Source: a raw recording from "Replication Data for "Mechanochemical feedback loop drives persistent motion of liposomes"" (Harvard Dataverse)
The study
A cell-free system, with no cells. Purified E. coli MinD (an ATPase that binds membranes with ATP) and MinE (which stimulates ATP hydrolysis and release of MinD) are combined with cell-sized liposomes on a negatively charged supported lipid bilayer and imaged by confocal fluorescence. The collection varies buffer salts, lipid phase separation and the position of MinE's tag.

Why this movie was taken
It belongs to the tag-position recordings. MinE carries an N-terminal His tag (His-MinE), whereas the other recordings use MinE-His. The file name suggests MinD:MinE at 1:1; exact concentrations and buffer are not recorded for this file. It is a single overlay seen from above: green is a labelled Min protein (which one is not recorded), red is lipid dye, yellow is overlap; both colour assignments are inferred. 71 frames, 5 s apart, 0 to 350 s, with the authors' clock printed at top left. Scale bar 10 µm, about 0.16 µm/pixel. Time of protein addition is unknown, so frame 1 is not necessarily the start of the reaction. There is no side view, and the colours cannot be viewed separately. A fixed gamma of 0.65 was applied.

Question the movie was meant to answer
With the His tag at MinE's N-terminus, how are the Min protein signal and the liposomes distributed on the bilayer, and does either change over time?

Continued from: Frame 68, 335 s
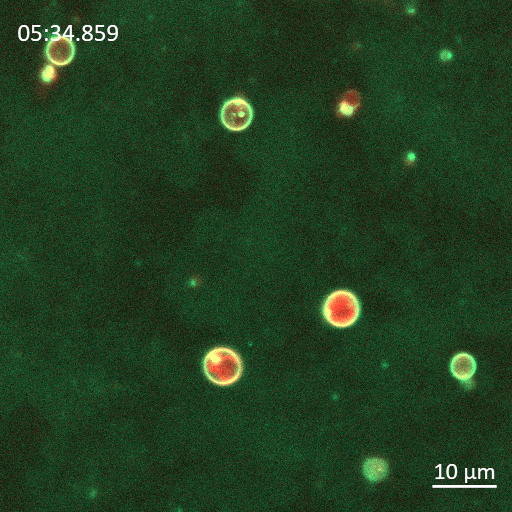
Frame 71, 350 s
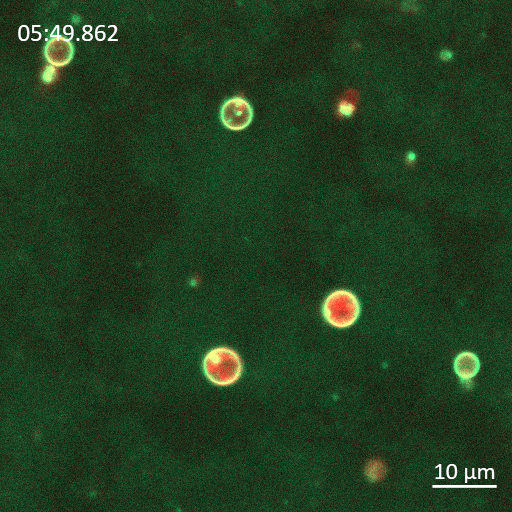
The liposome below the tethered one now releases its Min protein, so release is not confined to the smallest vesicles. Its Min signal fades from 340 s and by 350 s is about a quarter of its level at 310 s, in the same place, as nearby bilayer clears. Its lipid signal does not fall with it, so MinE-stimulated release fits better than a focus change. Binding lasted roughly 35–40 s. The liposome does not return to its original state, because its lipid signal remains well below its level before 310 s. One binding and one release do not yet make an oscillation.

The upper-left liposome remains coated 305 s after recruitment, and the nested and lipid-filled ones also keep their coats, so liposomes differ in how firmly they hold Min. The paired vesicle has not yet rebound protein.

On the bilayer, the sixth front advances about 7 µm, near 0.5 µm/s, filling the zone below the nested liposome. The local cycle time is unchanged, but the contrast between bound and cleared membrane has fallen by about a third as the pattern has become patchier. His-MinE thus sustains waves to the end, with no clear transport of the large liposomes by them.

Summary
MinD-ATP binds anionic lipid cooperatively and recruits MinE, which triggers hydrolysis and release; MinD recovers by exchanging ADP for ATP. That chemistry is known from other work. Here, it fits the Min waves that cross the flat bilayer from 0 to 350 s at about 0.4–0.6 µm/s. A spot is revisited about every 62 s over most of the field, and about every 65 s in the path of the main fronts, with no drift in timing. From about 40 s, Min patches also form ahead of fronts and merge with them, so recovered bilayer probably seeds new binding. The contrast between bound and cleared bilayer falls by about a third as the pattern becomes patchier.

Liposomes follow this cycle unevenly. Small fixed vesicles switch almost completely: one binds and releases with the first three fronts and then stays Min-poor, and one near the upper right skips a pass and then switches every 65–75 s. A small paired vesicle loses its coat by 250 s, regains it by 285 s and loses it by 335 s. The nested liposome's rim cycles partially, most clearly at 130–165 s, and then hardly at all. The upper-left liposome gains a coat at 40–45 s and keeps it, and the lipid-filled ones stay coated. The right-edge liposome shrinks at 45–50 s and swings on an apparent tether until about 235 s. The one below it changes abruptly at 305–310 s, losing lipid signal as it gains Min, and releases that Min by 350 s.

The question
The movie answers this partly. Min signal forms broad bands on the bilayer, and both bands and gaps move: compare the main front at 0, 80 and 165 s. Fronts become patchier by 240–350 s, but waves do not stop. Min also coats most liposome rims.

Liposomes are sparse and scattered. The nested and lipid-filled ones stay within about 1 µm of their starting positions as fronts pass, while loosely held liposomes and vesicles drift, swing or change focus. No movement clearly follows the waves, so transport is not shown.

The tag's effect cannot be isolated. Two MinE-His recordings of the collection show a fine MinE mesh instead, which in the one followed closely is nearly stationary, but buffer, age and frame interval differ. The spacing here, about 35 µm, is close to the roughly 30 µm reported as the lower limit for wild-type MinE, whereas mutants with weakened membrane binding could go down to about 10 µm (PMC5473585). So the N-terminal tag probably leaves MinE's membrane contact largely working. The movie cannot identify the labelled protein or resolve height.

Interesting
Liposomes hold Min for different times: the upper-left coat lasts over 305 s, small-vesicle coats about 25–50 s. Lipid charge, curvature or bilayer contact could set release. Small-vesicle cycling is well supported, because lipid signal stays constant while Min switches. Skipped passes and the vesicle that drops out suggest a binding threshold that can be missed. The brightest rims saturate, so weak cycling of persistent coats could be hidden. Testing would combine unsaturated z-stacks with separate MinD and MinE labels, photobleaching of coats and liposomes of defined charge and size.

The right-edge liposome shrinks from about 5 to 4 µm and a Min- and lipid-rich tail appears, still visible at 350 s. The lower liposome's sudden change at 305–310 s may be a related membrane failure. Transient rupture could explain both; Min-driven deformation is also possible. The right-edge interior brightens in lipid as much as in Min, so protein entry is not shown. I am confident in lasting changes, less in rupture. An encapsulated dye, fast z-stacks and a no-ATP control would help.

The upper-left liposome becomes coated within 5–10 s, before the main front arrives, while touching a Min-coated partner. Contact might seed cooperative binding, but this is one event and lipid mixing is possible. Micromanipulated contacts between differently dyed liposomes could separate seeding from fusion.

